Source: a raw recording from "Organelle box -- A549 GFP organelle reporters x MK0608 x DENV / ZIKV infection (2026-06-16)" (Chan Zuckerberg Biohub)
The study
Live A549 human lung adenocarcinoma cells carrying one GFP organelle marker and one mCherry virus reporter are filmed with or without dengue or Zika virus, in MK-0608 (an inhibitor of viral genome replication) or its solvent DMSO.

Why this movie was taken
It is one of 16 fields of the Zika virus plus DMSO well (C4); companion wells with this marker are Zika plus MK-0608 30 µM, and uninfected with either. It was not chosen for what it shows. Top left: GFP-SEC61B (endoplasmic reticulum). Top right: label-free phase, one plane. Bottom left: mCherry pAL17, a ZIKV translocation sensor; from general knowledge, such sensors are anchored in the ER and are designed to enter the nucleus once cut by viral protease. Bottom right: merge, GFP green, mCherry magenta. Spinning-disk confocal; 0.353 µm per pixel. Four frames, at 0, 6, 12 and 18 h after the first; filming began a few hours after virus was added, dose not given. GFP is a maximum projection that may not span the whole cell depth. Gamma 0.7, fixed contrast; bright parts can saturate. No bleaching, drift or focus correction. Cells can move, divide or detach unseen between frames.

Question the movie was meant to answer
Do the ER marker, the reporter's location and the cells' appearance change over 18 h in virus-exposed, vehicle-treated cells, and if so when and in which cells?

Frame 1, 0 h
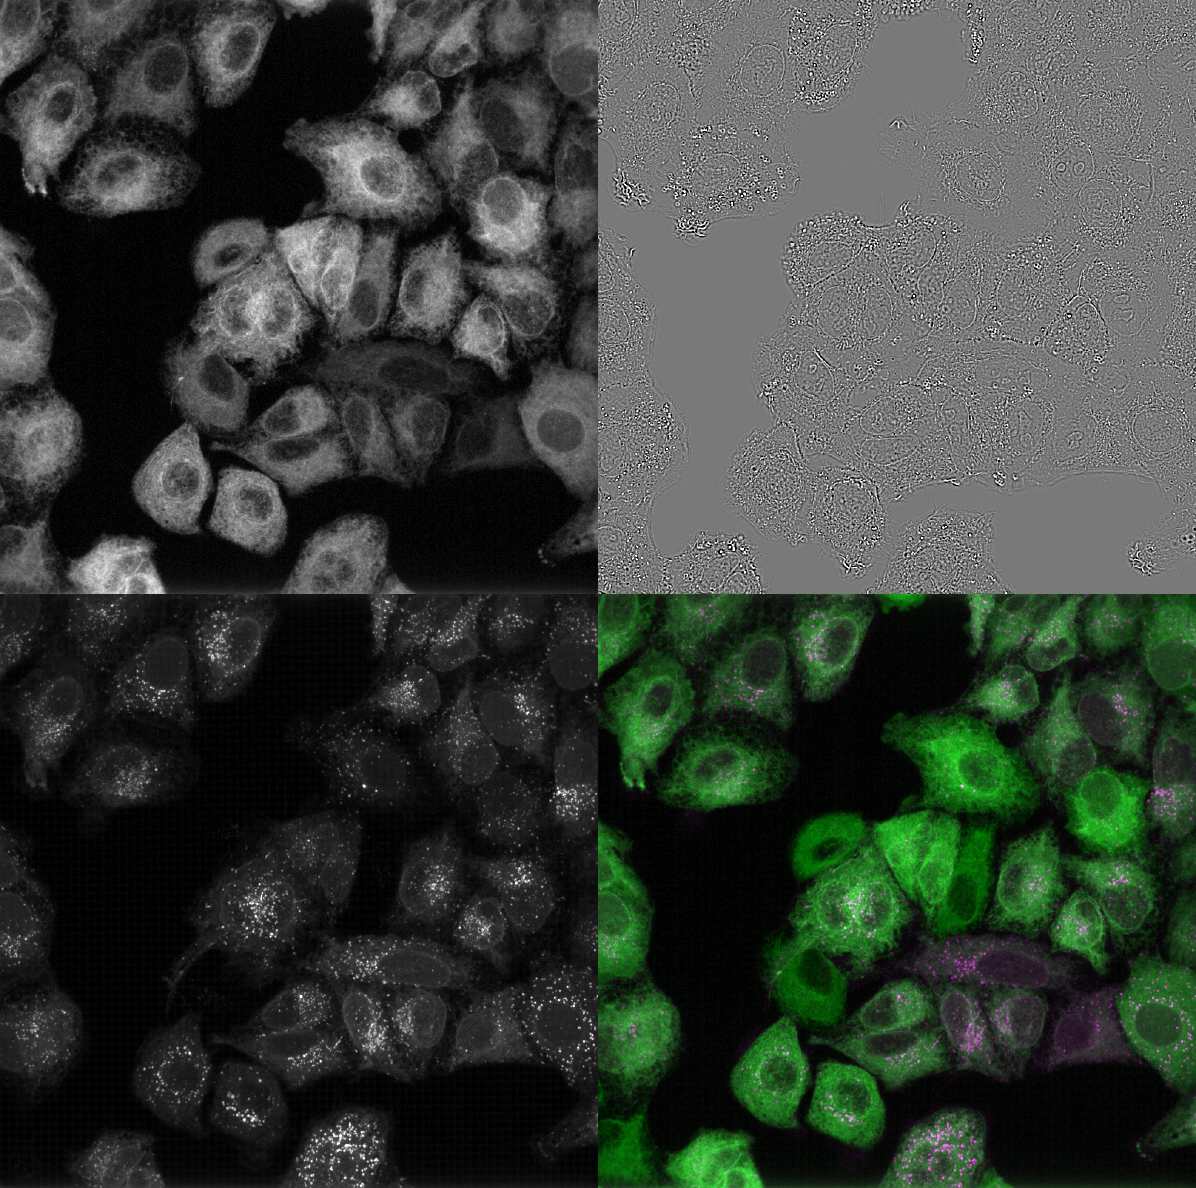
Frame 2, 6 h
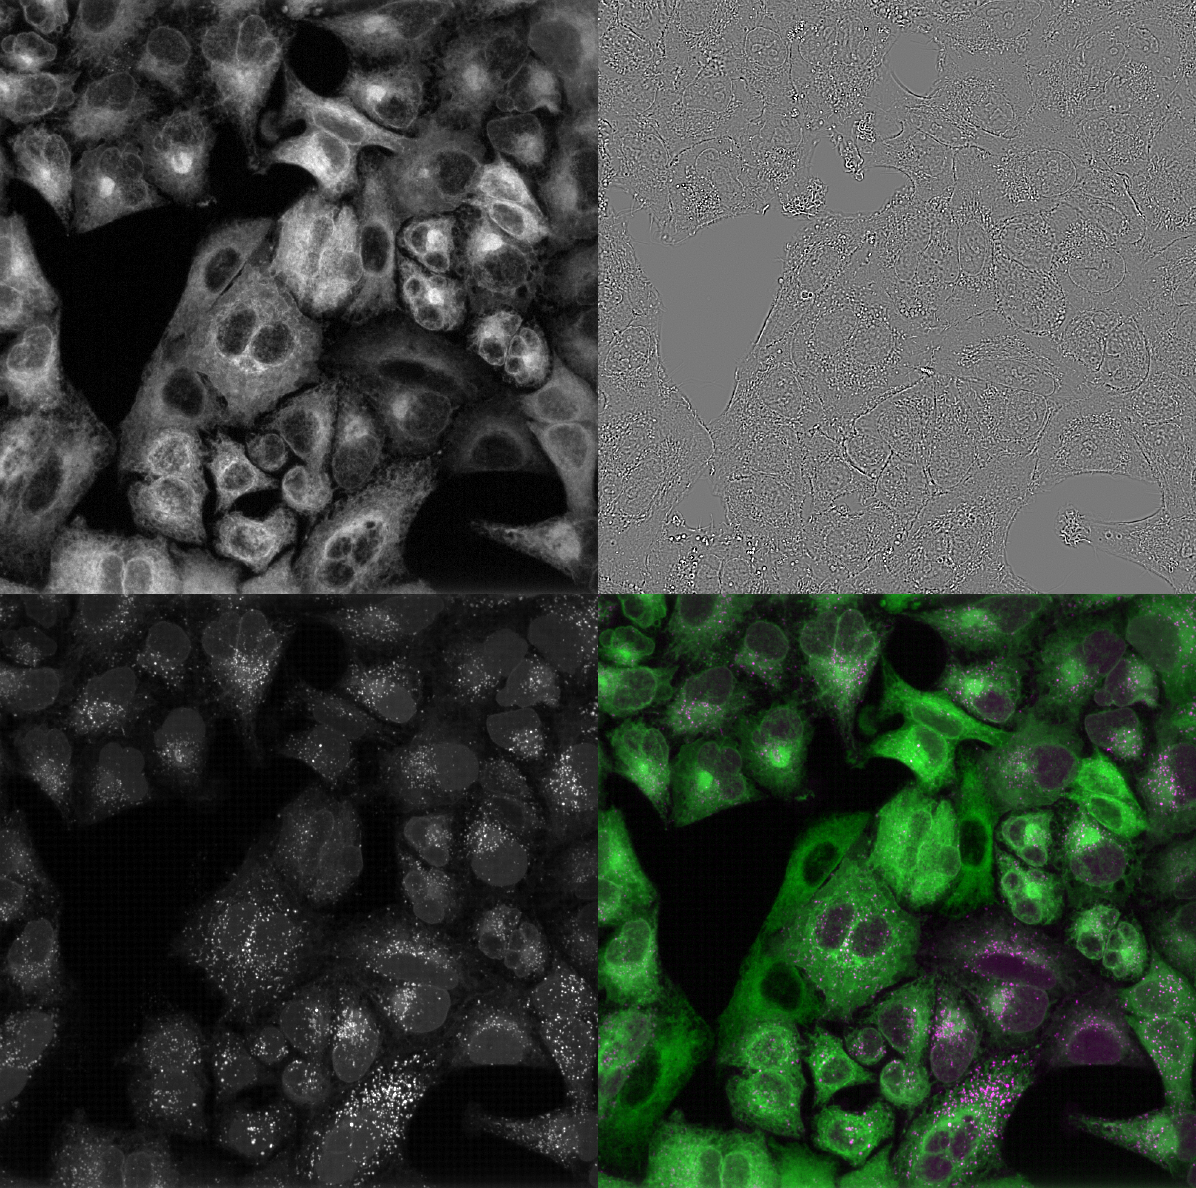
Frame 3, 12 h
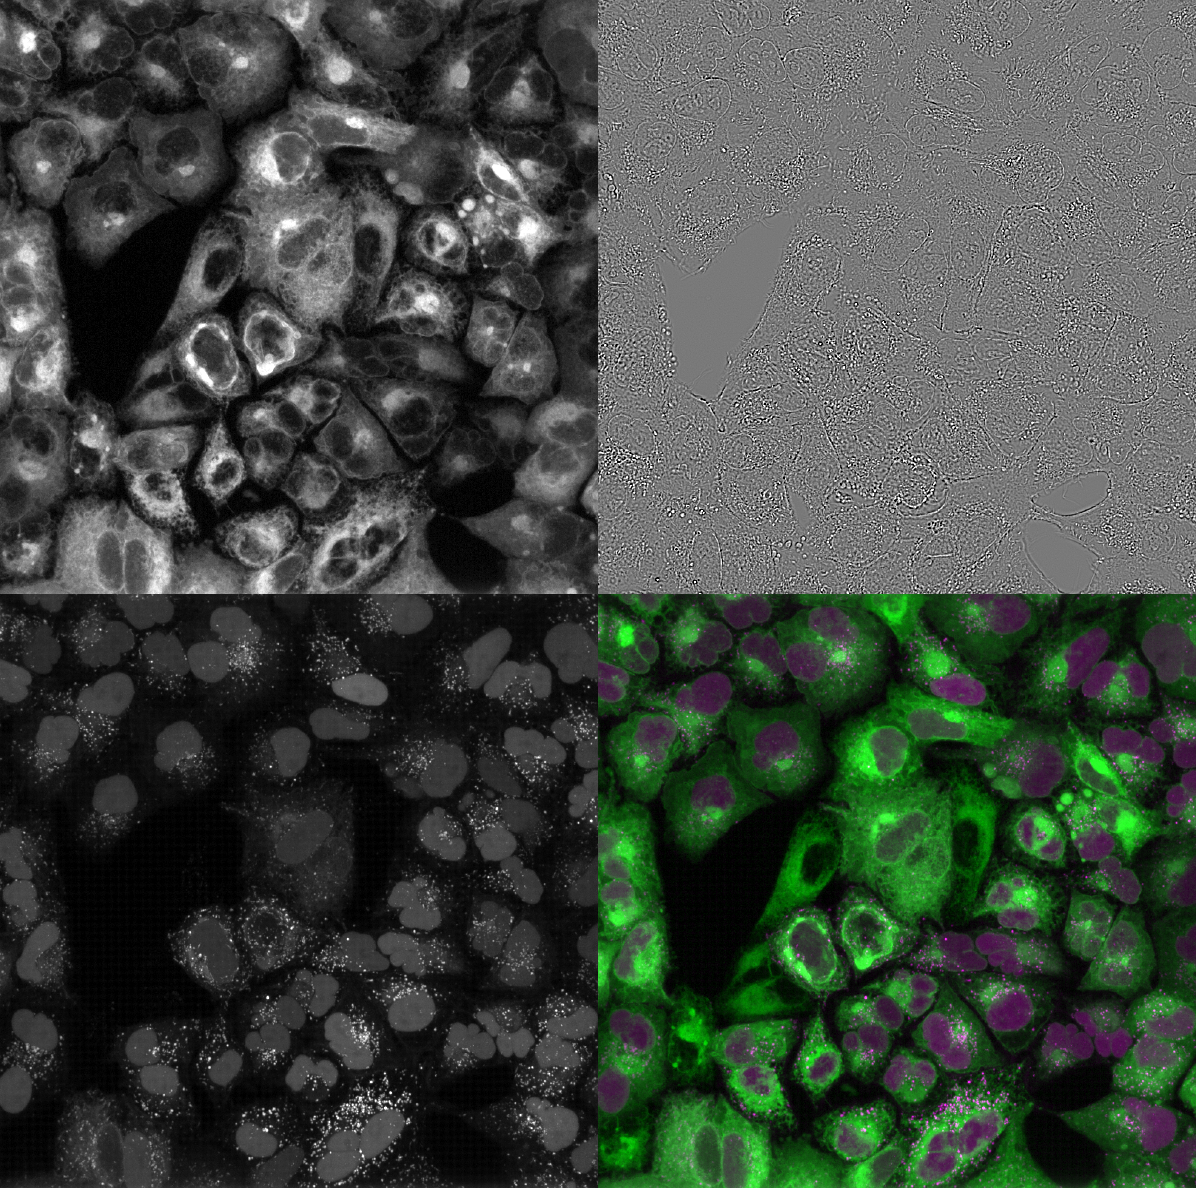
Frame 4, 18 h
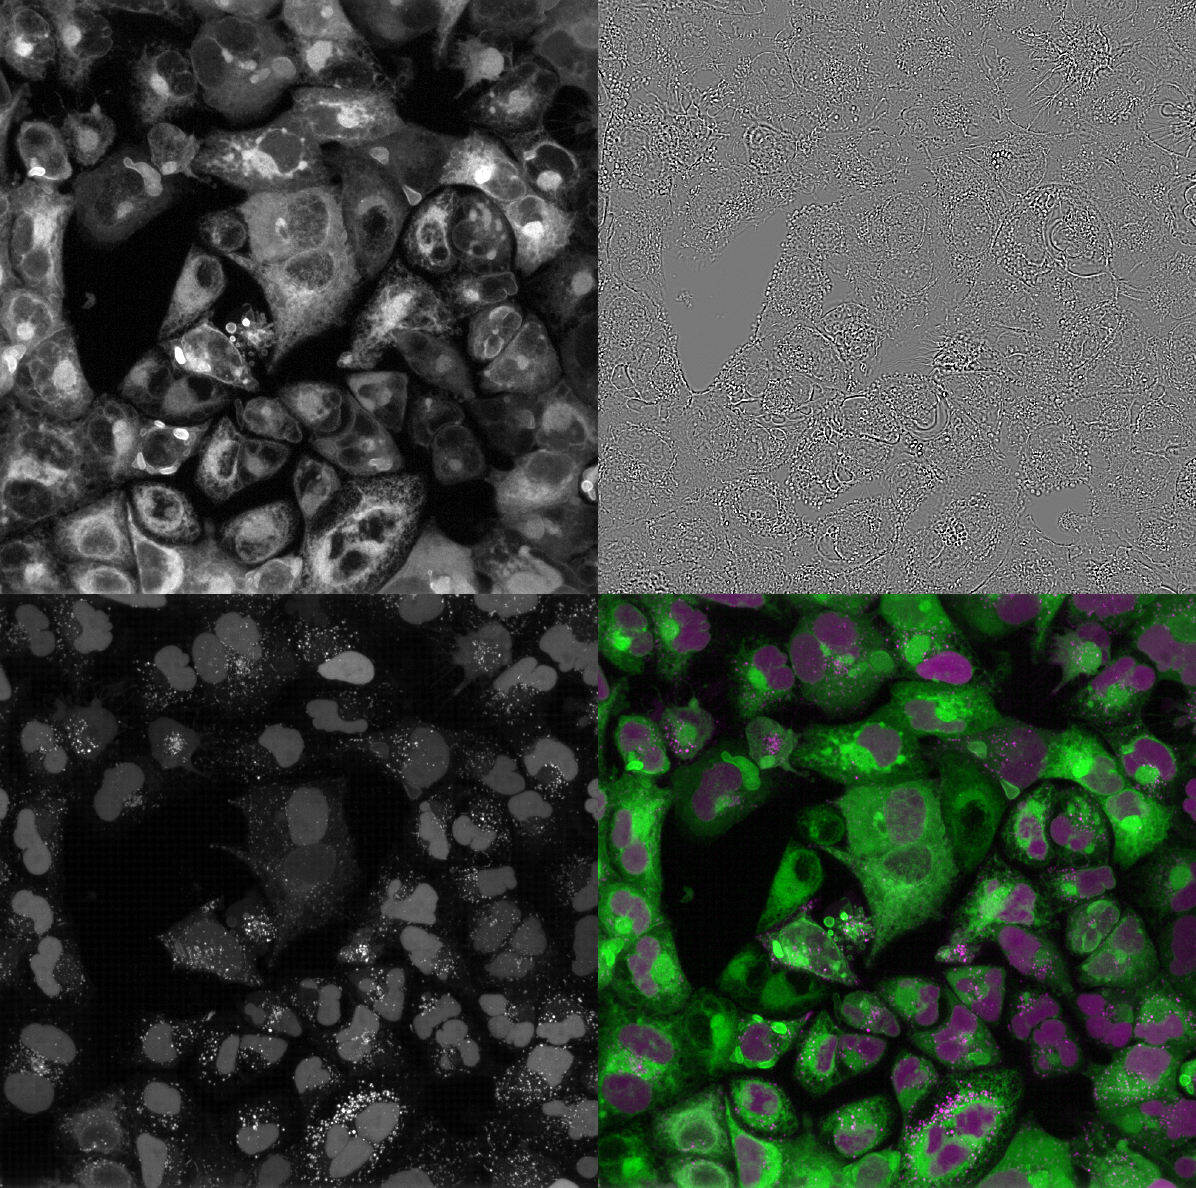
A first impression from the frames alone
Thick ER collars with little nuclear sensor may mark a separate route that ends in collapse. Seen: at 12 h two adjacent cells surround their nuclei with a bright, thick SEC61B collar rather than a one-sided mass. One has modest nuclear sensor and the other a nucleus darker than its cytoplasm. At 18 h a shrunken angular cell and a body shedding SEC61B-rimmed vesicles occupy the site. Inference: this may be ER stress or ER whorling leading to death, and low nuclear sensor may reflect failed import, failed translation or early infection rather than no infection. If the neighbours are sisters, as their position suggests, their shared form and fate could also be inherited. Identity across the six-hour gaps is not proven.

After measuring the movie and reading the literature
Two ER-collared cells vanish; separate route unproven
In one Zika-exposed field, two neighbouring lung cells formed thick rings of endoplasmic reticulum around nuclei holding little virus reporter, and six hours later a shrunken cell and a fragmenting body stood there, but too few such cells exist to say that the rings mark a separate road to death.

What cannot be decided comes first. Whether low-sensor collared cells die more often than others needs dense tracking and more cells. I found three: two apparently lost, as one adjacent pair, and one (C4_12) with two sensor-bright nuclei at its site six hours later. An automatic fate test seemed to favour survival of collared nuclei (20 of 21), but viewing those 21 showed mostly one-sided masses or bright rims, and one counted survivor is a shrunken round cell. I withdraw it.

What is seen. At 12 h two adjacent cells carry SEC61B rings over 65% and 75% of the nuclear edge. One nucleus holds modest sensor (N/C 2.9); the other is level with its outer cytoplasm (1.0), darker only than the ring and puncta. The field median is 6.2, uninfected cells about 2. Red in the rings is ordinary for dense GFP masses in these movies. By 18 h an angular cell and a granular ball shedding SEC61B-rimmed vesicles occupy the site. The binucleate cell at 6 h and the two cells at 12 h hold nearly equal total GFP and mCherry, which favours identity without proving it.

What it probably means. Dense SEC61B masses are common in the infected DMSO fields, delayed in the one MK-0608 movie and missing from the one uninfected movie. I infer that the collar is a variant of this compaction. About five ring-bearing cells with strong nuclear sensor keep a bright nucleus at 18 h, so a ring alone need not end in collapse; they say nothing about low-sensor cells.

Why the sensor is low is untested. Equal nuclear and cytoplasmic signal in the angular cell, and diffuse sensor in shrunken C4_6 cells where a very bright nucleus had been, suggest loss of nuclear retention. Against that, cell 2 shows no cytoplasmic rise and has less total red than its partner. Six-hour nuclear signal is near the uninfected level, so it may never have accumulated cleaved sensor. Its lobed dark interior resembles a mitotic-looking uninfected cell, making mitosis a serious rival. Maximum projection may close or thicken the rings, and local focus may dim a nucleus.

Literature. Perinuclear ER concentration by Zika (PMC10754076) and death after reporter translocation in A549 cells (PMC5850402) are known; envelope damage and mitotic catastrophe too. What remains new is only the combination, in one pair of cells.

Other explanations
1. Cell 2 in, or stuck in, mitosis (about 25%). For: N/C 1.0, irregular dark lobes like a mitotic-looking uninfected cell; the C4_12 low-sensor ring cell has two sensor-bright nuclei at its site at 18 h. Against: no rounding, no DNA channel; cell 1 has a smooth oval nucleus.
2. Separate low-sensor collar route to death (about 10%). For: 2 of 3 low-sensor ring cells apparently lost. Against: C4_12 cell; both losses are one adjacent, possibly sister, pair, so effectively one event.
3. Failed import, weak expression or early infection (about 15%). For: 6 h nuclear levels are no higher than uninfected, so cell 2 may never have accumulated cleaved sensor. Against early infection: ER compaction is advanced.
4. Shared inherited fate: cannot tell, one pair.
5. Tag-driven organised smooth ER: absent in the one uninfected movie; virus plus tag not excluded.
6. Other cells moved in: not excluded; content balance argues against.
Percentages overlap.

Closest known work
Nearest: PMC10754076 (opened in part): live imaging of ZIKV concentrating ER into perinuclear main replication compartments. Same compaction; passages read do not link shape to death.
PMC5850402 (opened in part): A549 with ZIKV NLS reporter; over half of cells die within 16 h of translocation, signal can weaken later; cells without translocation rarely die. No ER marker.
PMC13517270 (opened in part): ZIKV compartment is a toroid beside the nucleus, around the centrosome; here the ring encloses the nucleus.
PMC9640912 (opened in part): ER-anchored NLS reporter; nuclear signal correlates with perinuclear ER intensity in DENV (Figure 8 caption).
PMC7354628 (opened in part): ZIKV/DENV alter nuclear envelope and nucleoporins.
PMC9093132 (opened in part): ZIKV mitotic catastrophe in progenitors.
PMC5180086: abstract only.
Left as new: only the combination of a nucleus-encircling ring with low sensor before apparent loss, in one pair of cells.

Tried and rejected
- Automatic collar score and fate by proximity (20/21 collar, 38/49 one-sided, 55/72 smooth): withdrawn as tests. The score is set by GFP level and a fixed 0.55 cut-off, fires in C4_6 and C4_8 already at 6 h (5 and 9 nuclei), missed both focal cells, and does not separate rings from masses. A random nucleus falls within 30 px in 38% of placements, so matches are not lineage.
- The same score's weak correlation with sensor (r -0.10, -0.17, +0.26, -0.17) is uninformative for the same reason.
- Projection and processing: GFP is a maximum projection, so it can merge ER from different depths, close gaps and brighten a ring, and fixed contrast saturates the crescents; ring thickness and completeness are therefore uncertain. It would not make two cells differ from neighbours in the same image. Whether red is projected is not stated; local focus could dim cell 2's nucleus.
- Field-wide bleaching or drift: neighbouring nuclei brighten and stay in place.

